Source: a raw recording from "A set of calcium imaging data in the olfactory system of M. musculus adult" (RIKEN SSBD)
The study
In vivo two-photon GCaMP imaging at several levels of the adult mouse olfactory system, comparing activity during nasal airflow (natural breathing, artificial sniffing or continuous flow) and during odors at several dilutions.

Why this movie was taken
It is one trial of a concentration series that also includes amyl acetate dilutions and blanks; it was not selected for what it shows. A living, tracheotomized mouse receives artificial sniffing (one cycle per 0.6 s, inferred) and ethyl hexanoate 1:2700 (inferred from the file label). GCaMP3 (brighter when calcium rises) is in mitral/tufted cells, probably their dendrites in glomeruli (inferred). Both panels show the same 509 x 24 µm strip, 0.66 µm per pixel, enlarged 3x. Top: gray fluorescence, lightly smoothed. Bottom: dF/F against the 48-53 s mean, blurred by 4 µm: black no change, red +30%, yellow +80%, white +150% or more, blue -25%, cyan -50%. There are 207 frames, 0.106 s apart, each the mean of 3 scans, covering 48.0-69.8 s of a 73 s recording. Stimulus times are not recorded; odor onset near 55 s is inferred from other trials, and offset is unknown. There is no breathing trace, motion or bleaching correction, or detector offset subtraction.

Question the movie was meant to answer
Does fluorescence in this strip change around the presumed odor period, where, in which direction, and is any change timed to the sniff cycle?

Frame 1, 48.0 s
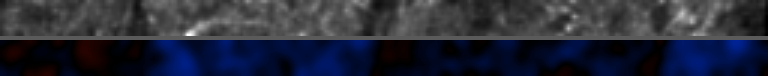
The mitral and tufted cells here are the output neurons of the olfactory bulb. Each normally sends a dendritic tuft into one glomerulus, where axons of sensory neurons sharing one odorant receptor release glutamate onto it, while local interneurons shape and restrain the response. Calcium entering through synaptic receptors and voltage-gated channels brightens GCaMP3, so the signal reports depolarization and spiking indirectly and with a lag. Airflow alone can drive this circuit, because many sensory neurons also respond to mechanical pressure. The experiment asks what ethyl hexanoate adds to, or subtracts from, activity paced by artificial sniffing.

The strip probably crosses several glomeruli: mottled, dendrite-rich neuropil is interrupted by darker gaps, and a thin curved process, perhaps a dendrite, runs through one zone. The cells are in the presumed pre-odor state, but their calcium is not uniform. Two broad territories, one beside that process and one near the far end, sit modestly below their own 48–53 s average, while the neuropil between and beside them lies close to it. Their edges roughly follow the gaps, which suggests glomerulus-wide dips, possibly the trough of a sniff-locked rhythm. A single frame cannot separate that from slow drift or tissue movement, and the weak patches elsewhere may be noise.

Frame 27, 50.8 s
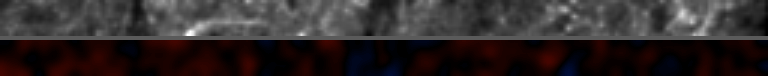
The mitral and tufted cells are already rhythmically active before the presumed odor: their calcium swings above and below its own average about every 0.6 s instead of holding steady. Averaged over each territory, the far end swings about 10% either side of its mean and the curved-process territory about 8%. Both are high near 49.4–49.5 s, low by 49.8 s, high again at 50.0 s and low near 50.3 s. Such regular reversals make slow drift an unlikely cause of the earlier dips.

The zone before the first dark gap swings less, about 4%, and later: it is below average at 49.4 s while the others are high, and raised when they dip at 50.3 s. It trails the far end by about 0.24 s, the curved-process territory by only about 0.07 s. Glomeruli probably follow each sniff with different delays, set by sensory input and local inhibition. The period matches the 0.6 s sniff cycle, but without an airflow trace the locking is unproven, and uneven tissue movement could contribute.

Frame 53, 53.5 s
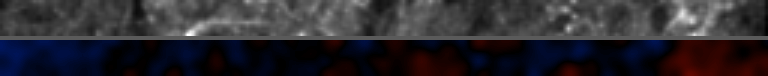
The mitral and tufted cells repeat the same rhythm before the presumed odor, with each territory keeping its place in the sequence. The far end turns up first: at 51.7 s it has already climbed above average while neuropil around the curved process is still just below, and the same happens at 53.5 s. Both are low at 52.1 s, when the far end reaches its trough, and both are high at 51.2 and 53.1 s. The first zone, about 0.24 s behind the far end, again runs nearly opposite, low at 51.2 and 53.1 s and back near its average at 52.1 s.

Successive peaks come about 0.6 s apart, one per presumed sniff. Fixed differences in timing probably reflect each glomerulus's airflow-driven input and local inhibition. The dendrites hold their lateral positions as they dim and brighten, which argues against sideways movement, but not against small shifts in depth. Nothing yet stands out from this baseline.

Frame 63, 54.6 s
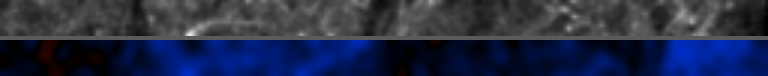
The mitral and tufted cells go through nearly two more cycles of their roughly 0.6 s rhythm. Dendrites around the curved process are raised at 53.6–53.7 s, low at 54.0 s, weakly raised at 54.2 s and low at 54.6 s. The first zone keeps its delay, dipping near 53.5 and 54.1–54.2 s and returning to near average by 54.6 s.

The far-end territory is high at 53.5 s, just before the curved-process territory rises, so it leads the sequence. It peaks about 6–7% above average at 53.6 and 54.1 s, then drops to about 14% below, much like the trough one cycle before.

Waning airflow drive plus local inhibition probably produces these troughs. They come before the presumed odor and fit the existing rhythm, so I would not call the last one odor suppression. Such fast falls are demanding for GCaMP3, and depth movement from the mouse's own tracheal breathing could add to them, although a blank trial of the series has the same 0.60 s period and order, which favors pacing by the artificial sniffs.

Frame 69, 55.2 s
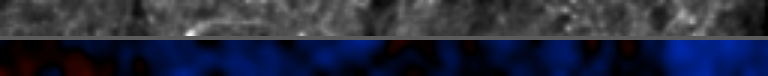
The mitral and tufted cells complete one full cycle of their existing rhythm in about 0.6 s, with no clear odor response yet. The far-end dendrites lead: they climb from their trough to near average by 54.7 s, peak modestly at 54.8 s, and are already low at 55.0 s. Neuropil around the curved process is still low at 54.7 s, is raised at 54.8 and 54.9 s, and sinks by 55.1 s, a little under 0.1 s behind. The first zone is lowest around 54.7–54.8 s and slightly raised by 55.0 s, about 0.24 s behind the far end, more than a third of a cycle.

This staggered sequence is hard to explain by one uniform tissue movement. Airflow drive reaching each glomerulus at a different delay, then curtailed by local inhibition, is the likely cause. The troughs at 54.6 and 55.2 s are similar, so passing the presumed onset has added no obvious suppression; odor may not yet have reached the receptors.

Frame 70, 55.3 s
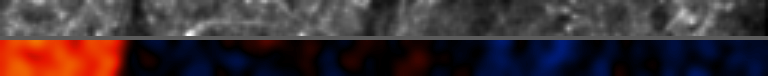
The mitral and tufted cells of the first zone have abruptly become strongly active, the first change that clearly exceeds the rhythm. Between 55.2 and 55.3 s their dendrites go from about average to roughly 30–45% above it throughout the zone, stopping sharply at the first dark gap. That boundary suggests one glomerulus, whose sensory axons probably express a receptor sensitive to ethyl hexanoate. Shared glutamate input and electrical coupling between the tufts could recruit them almost together.

Timing also sets it apart: one cycle earlier, near 54.7 s, this zone was near its trough. The odor therefore probably drives these cells earlier in the sniff than airflow alone does, rather than just enlarging the old rhythm.

Dendrites around the curved process and at the far end only recover toward average, as they did before. Fine structures brighten in place, so tissue movement or a general brightness change is unlikely. Whether the response persists or repeats with each sniff is still open.

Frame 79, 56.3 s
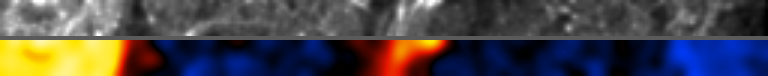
The mitral and tufted cells of the first zone now hold a sustained odor response that builds over two sniffs. Their calcium rises to nearly 100% above average at 55.5 s, dips to about 85% at 55.7 s, climbs again to about 120% at 56.0 s, with hot spots near 150%, then falls back to about 95% by 56.3 s. The roughly 0.6 s between peaks suggests fresh sensory input with each sniff, adding to calcium and GCaMP3 signal that has not yet decayed.

A second site joins later and more gradually: an oblique, process-like band beside the next major gap rises weakly from 55.4–55.6 s, then strengthens at 55.9–56.0 s and holds near 30%. These may be dendrites of another responsive glomerulus lying mostly outside the strip, with weaker or slower input.

The far end keeps cycling, but its peaks drop below average from the first odor sniff, to -2% and -4% instead of +6 to +9%, and its trough at 56.3 s is slightly deeper. The curved-process peaks also shrink. In a blank trial the far-end peaks stay slightly above average at this time, so lateral inhibition is plausible.

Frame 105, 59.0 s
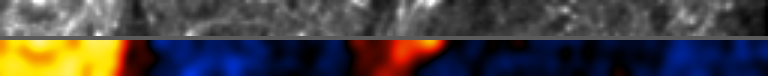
The mitral and tufted cells of the first zone keep responding once per sniff while the response slowly declines. Their peaks fall from about 113% above average at 56.7 s through 110, 103 and 89% to 81% at 59.0 s, with dips of 20–35 points between them. These peaks now follow the far end's by only about 0.05 s, against 0.24 s before odor, so odor drives the cells earlier in the sniff. Sensory adaptation and feedback inhibition of the axon terminals probably weaken each input, while GCaMP3 decays only partly between sniffs. The oblique band also pulses with each sniff, slightly weaker by 59.0 s.

The curved-process territory still cycles, just reaching average near 56.7 and 57.9 s and averaging about 6% below. The far end peaks 6–8% below average and dips to about 20% below, with its swing cut by about 40%. Neither change appears in a blank trial, which argues against bleaching and for odor-evoked inhibition; in awake mice, stronger odor excitation is likewise accompanied by stronger suppression of some mitral/tufted glomeruli [PMC11908152]. A depth shift could still contribute.

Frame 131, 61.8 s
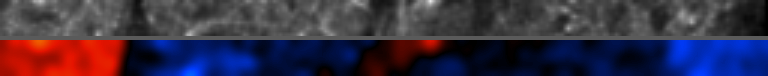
The mitral and tufted cells of the first zone are still driven by the odor on every sniff, on a declining level. Their peaks fall steadily from about 80% above average at 59.0 s through 79, 72 and 67% to 62% at 61.4 s, and the dips between them from about 46% to 34%, with 28% at 61.8 s. Receptor adaptation or presynaptic inhibition probably weakens each sniff's input. Odor ending is also possible, but 61.8 s falls at the trough phase, so it cannot show that. The oblique band fades over the same sniffs, from peaks of 23% to 18% at 60.9 s, and its next peak, due near 61.5 s, is missing.

The far-end cells keep their rhythm at a lowered level, with troughs of 16–21% below average and peaks still 5–8% below, until one near -2% at 61.3 s. The curved-process territory averages about 8% below, its swings smaller and slightly later in the sniff than before odor. Both fit lateral inhibition. A blank trial shows no comparable decline, so bleaching is unlikely, but a local depth shift could contribute.

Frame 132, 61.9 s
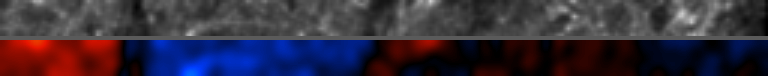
The first zone's mitral and tufted cells now fail to rise when a sniff should drive them. Between 61.8 and 61.9 s their calcium keeps falling, from about 28% to 18% above average, at the phase where it rose by about 10–15 points in the last few odor sniffs. Odor drive to this glomerulus has therefore probably failed or ended, leaving calcium and GCaMP3 signal to decay. The oblique band stays faintly raised.

The far-end cells do start their new cycle: they climb within about 0.1 s from roughly 18% below average almost back to it, and fine dendrites there brighten in place. Neuropil just before them also turns from slightly below to slightly above average. Dendrites around the curved process instead sink further, to about 14% below. Airflow input is thus probably still arriving, as it did before odor, with the far end leading.

Opposite changes in neighboring territories cannot come from bleaching or a uniform brightness change, though uneven depth movement could add to such a fast rise.

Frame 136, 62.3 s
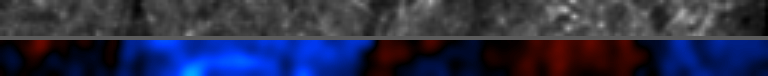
The mitral and tufted cells of the first zone now lose their odor-evoked calcium, falling steadily from about 18% above average at 61.9 s to average by 62.3 s. Counting 0.6 s sniffs from the highs at 60.8 and 61.4 s, another peak was due near 62.0 s, and none appears. The odor has therefore probably ended or become too weak to drive this glomerulus. The smooth fall fits slow calcium and GCaMP3 decay.

The far-end cells peak about 7% above average at 62.0 s and are low again by 62.3 s, back to a pre-odor peak height, consistent with inhibition lifting there. Neuropil just before them jumps to about 14%, locally over 20%, at 62.1 s, possibly an off response or release from inhibition.

Dendrites around the curved process miss the peak due near 62.1 s and sink to about 20% below average, the process itself further. Inhibition at odor offset could hold these cells down. However, the same territory skipped one sniff before odor in an amyl acetate trial, so a spontaneous lapse is possible, as is a local depth shift.

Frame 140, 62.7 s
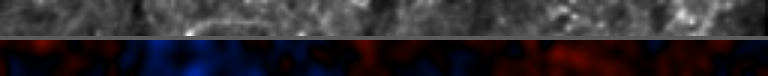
The mitral and tufted cells around the curved process now rise with a sniff again after missing a cycle. Their calcium is still about 17% below average at 62.5 s, then jumps in one sample to about 6% below at 62.6 s. By 62.7 s the farther half is near average, while the part nearest the first gap still lags. The far-end cells rise first, from about 7% below average at 62.4 s to 8–9% above by 62.5–62.6 s, so the old lead is preserved.

These rises come about 0.6 s after the last far-end peak and suggest a fresh airflow-driven input arriving as inhibition relaxes. The far end is back within its pre-odor range, so it shows recovery rather than rebound. Neuropil just before it reaches about 8–9%, a little more than before odor. A depth shift could still contribute around the curved process, since the process itself fades and returns.

The first zone stays near average through another sniff, strengthening the case that effective odor drive has ended.

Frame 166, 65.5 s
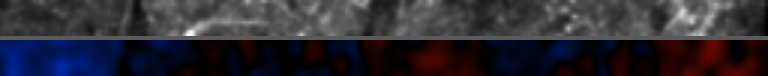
The mitral and tufted cells around the curved process climb sniff by sniff from depressed to overactive. Their peaks rise from about 4% above average at 63.2 s to 12% at 63.9 s, 14% at 64.5 s and 17% at 65.0 s, while the troughs between lift from 13% below at 63.0 s to about average by 65.4 s. The whole rhythm has thus moved up. Rebound as inhibition lifts is possible. But amyl acetate trials that excite this territory also leave it raised afterward, and a blank trial does not, so an odor after-effect need not require prior suppression.

The increase stops sharply at the next major gap, which argues against a general brightness change. The curved process regains its usual contrast with the neuropil, so a depth shift is less likely than during the dip.

The far end keeps cycling near its pre-odor size, with a trough at 64.1 s. The first zone also cycles, between about 10% below average and average, somewhat depressed. Its peaks now nearly coincide with those around the curved process instead of following them by about 0.17 s.

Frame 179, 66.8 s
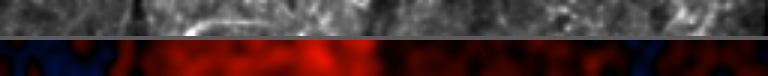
The mitral and tufted cells around the curved process keep overshooting on successive sniffs, so this is a lasting after-effect, not one rebound burst. Their calcium peaks about 16% above average at 65.7 s, 15% at 66.2 s and 17% at 66.8 s, and falls to near average or just below at 65.5, 66.0 and 66.6 s. The swings are only slightly larger than before odor, about 9% either side against 7–8%; what has changed most is the level they ride on, now about 7% above average. A raised resting calcium or drive, with little change in gain, describes it better.

The far-end cells stay in the old sequence: they are raised at 65.6 and 66.7 s, just before the curved-process peaks, and low at 65.9 and 66.5 s. Airflow timing thus looks intact while one territory sits higher, perhaps through reduced local inhibition or stronger sensory release.

The first zone cycles at about 5% below average. A blank trial shows almost no such fall, so depression after odor is more likely than bleaching.

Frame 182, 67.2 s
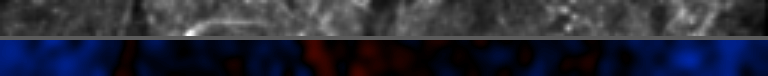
The mitral and tufted cells around the curved process finish another raised cycle. Their calcium is about 17% above average at 66.8 s, thins by 66.9 s and drops through 67.0 s to just below average at 67.2 s, while dendrites near the next major gap remain weakly raised. The far-end cells lead as before, falling from slightly raised to about 9% below average.

Airflow drive probably wanes while local inhibition truncates firing. The curved-process trough matches the one at 66.6 s, so the raised level has not visibly sunk over this cycle.

The first zone drops to about 7–9% below average from 67.0 s. Twenty sniffs earlier, at 55.2 s, it was about average, so its activity now looks both depressed and shifted earlier in the sniff. Since the outer zones dim together, a depth shift could contribute, and bleaching could lower the first zone's baseline, though not this quickly.

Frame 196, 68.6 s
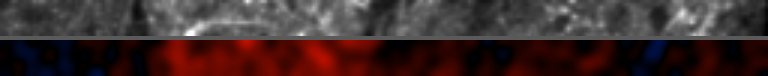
The mitral and tufted cells around the curved process keep firing on each sniff from their raised level. Their calcium peaks about 15, 14 and 13% above average at 67.5, 68.1 and 68.6 s, and dips to a few percent below at 67.8 and 68.4 s. The peaks are slightly lower than the 17% at 66.8 s, so the after-effect may be relaxing slowly. Stronger airflow-driven release or weaker local inhibition probably sustains it.

The far-end cells still lead: at 67.9 s they are raised while the curved-process territory is only beginning to rise, and by 68.1 s they have fallen as it peaks. This staggering is hard to explain by one uniform depth shift.

The first zone also cycles, dipping to about 9% below average at 67.8 and 68.4 s and returning close to average at 67.5, 68.1 and 68.6 s. It now peaks and dips with the curved-process territory instead of nearly 0.2 s later, suggesting altered sniff timing, though shared depth movement could contribute. Its returns on each sniff show that bleaching alone cannot explain the dips.

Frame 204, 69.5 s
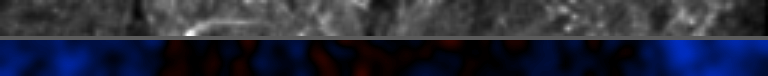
The mitral and tufted cells run through another sniff cycle, with the glomerular order and the after-effects of odor still in place. The far-end dendrites lead again: about 8% below average at 69.0 s, they are 6% above by 69.1 s, while the curved-process territory is still slightly below average. The latter peaks at 69.2–69.3 s, one 0.6 s sniff after 68.6 s, then both fall. Airflow probably delivers this timed input, and local inhibition curtails it.

The curved-process peak is about 11% above average, down from 13% one sniff before and 17% at 66.8 s, so the after-effect is probably relaxing slowly.

The first zone stays below average, easing only to about 4% below at 69.3 s and dipping to 7–8% before and after, so lingering adaptation or inhibition probably outlasts the odor there. All territories dim together at 69.0 s, and the far end falls fast for GCaMP3 decay, so depth movement may add to the swings, although it cannot easily produce the stagger.

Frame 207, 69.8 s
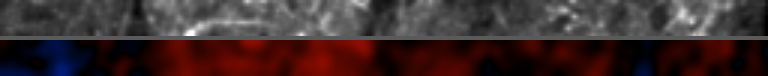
The mitral and tufted cells end the recording on one more sniff cycle, still in the old order. Far-end dendrites climb from about 12% below average at 69.5 s to 9% above at 69.7 s, then begin to fall. Neuropil beyond the second major gap starts rising weakly at 69.6 s. The curved-process territory is still about 5% below average then, near average at 69.7 s, and 11% above at 69.8 s, about 0.6 s after its last peak. Each glomerulus probably receives airflow-driven input at its own delay.

That peak is about as high as the previous one, so the raised level around the curved process, probably from reduced inhibition or stronger sensory release, is waning but outlasts the recording.

The first zone recovers from about 11% below average to near it, leaving a depressed patch. Its post-odor depression is therefore deepest at the sniff trough and nearly gone at the peak. Depth movement may enlarge these fast rises, but explains the staggered order poorly.

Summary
Mitral and tufted cells receive sensory glutamate in glomeruli, where local interneurons restrain them, and GCaMP3 reports the resulting calcium with a lag. Before odor (48–55.2 s), their dendrites already cycle every 0.60 s, by about 4–10% either side of average. The far-end territory leads, the curved-process territory follows by about 0.07 s, and the first zone by about 0.24 s.

At 55.3 s the first zone jumps about 40% above average, and it reaches about 120% by 56.0 s. It then pulses with every sniff on a declining level, from 113% peaks to 62% at 61.4 s, probably through sensory adaptation and presynaptic inhibition. It misses the next sniff and is at average by 62.3 s. An oblique band beyond the second gap responds later and more weakly.

Meanwhile the far end averages about 12% below average with swings cut by 30–40%, and the curved-process territory about 6–8% below, consistent with lateral inhibition. Around 61.9–62.5 s the curved-process territory skips a sniff and reaches -20%. It then climbs over several sniffs to peaks of 14–17%, easing to 11% by 69.8 s. The first zone ends about 5–6% low. The far end keeps its lead throughout.

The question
Yes, for this trial. Fluorescence rises in the first zone, sharply at 55.3 s and most strongly at 56.0 s, and more weakly in the oblique band. It falls at the far end and, more modestly, around the curved process, which later rises above baseline (from 63.9 s). A blank trial shows none of these changes, so bleaching or the recording routine alone does not explain them.

The changes are paced by a 0.60 s cycle, the same period found in the blank and three amyl acetate trials, so timing to the artificial sniffs is very likely. It remains unproven without an airflow trace. Odor timing is inferred, this is one trial at this dilution, and uncorrected depth movement could contribute, especially around the curved process during the odor.

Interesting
1. The curved-process cells go from modest depression to a raised level lasting at least 5 s. Amyl acetate trials also leave this territory raised, even though they excite it, so rebound from inhibition is not required; reduced inhibition or stronger sensory release would also fit. I am fairly confident of the after-effect, less of its cause. The curved process fades more than its neuropil during odor, so a focus shift could exaggerate the depression. The skipped sniff near 62 s may be incidental, because one occurred before odor in another trial. Repeat with a calcium-independent red marker and volumetric imaging, then block GABA receptors locally.

2. Glomeruli keep a staggered order of airflow activity, with the far end leading in every trial compared. Receptor-specific airflow sensitivity or local inhibition could set each delay; airflow responses do differ between glomeruli [PMC13116878]. I am confident of the order, less of its cause. Record airflow, vary sniff rate, and image sensory axon terminals alongside mitral and tufted cells.

3. Odor moves the first zone earlier in the sniff, from about 0.24 s behind the far end to 0.05 s, and afterward it stays early, at about 0.12 s. Neither happened in a blank trial, or in the weaker amyl acetate trials, which barely drive this zone. Odor may therefore change sniff phase as well as amplitude, and strong activation may leave a lasting shift. Confidence is fairly high for the odor shift, moderate for the after-effect. Average many trials with odor onset at controlled sniff phases, across dilutions.

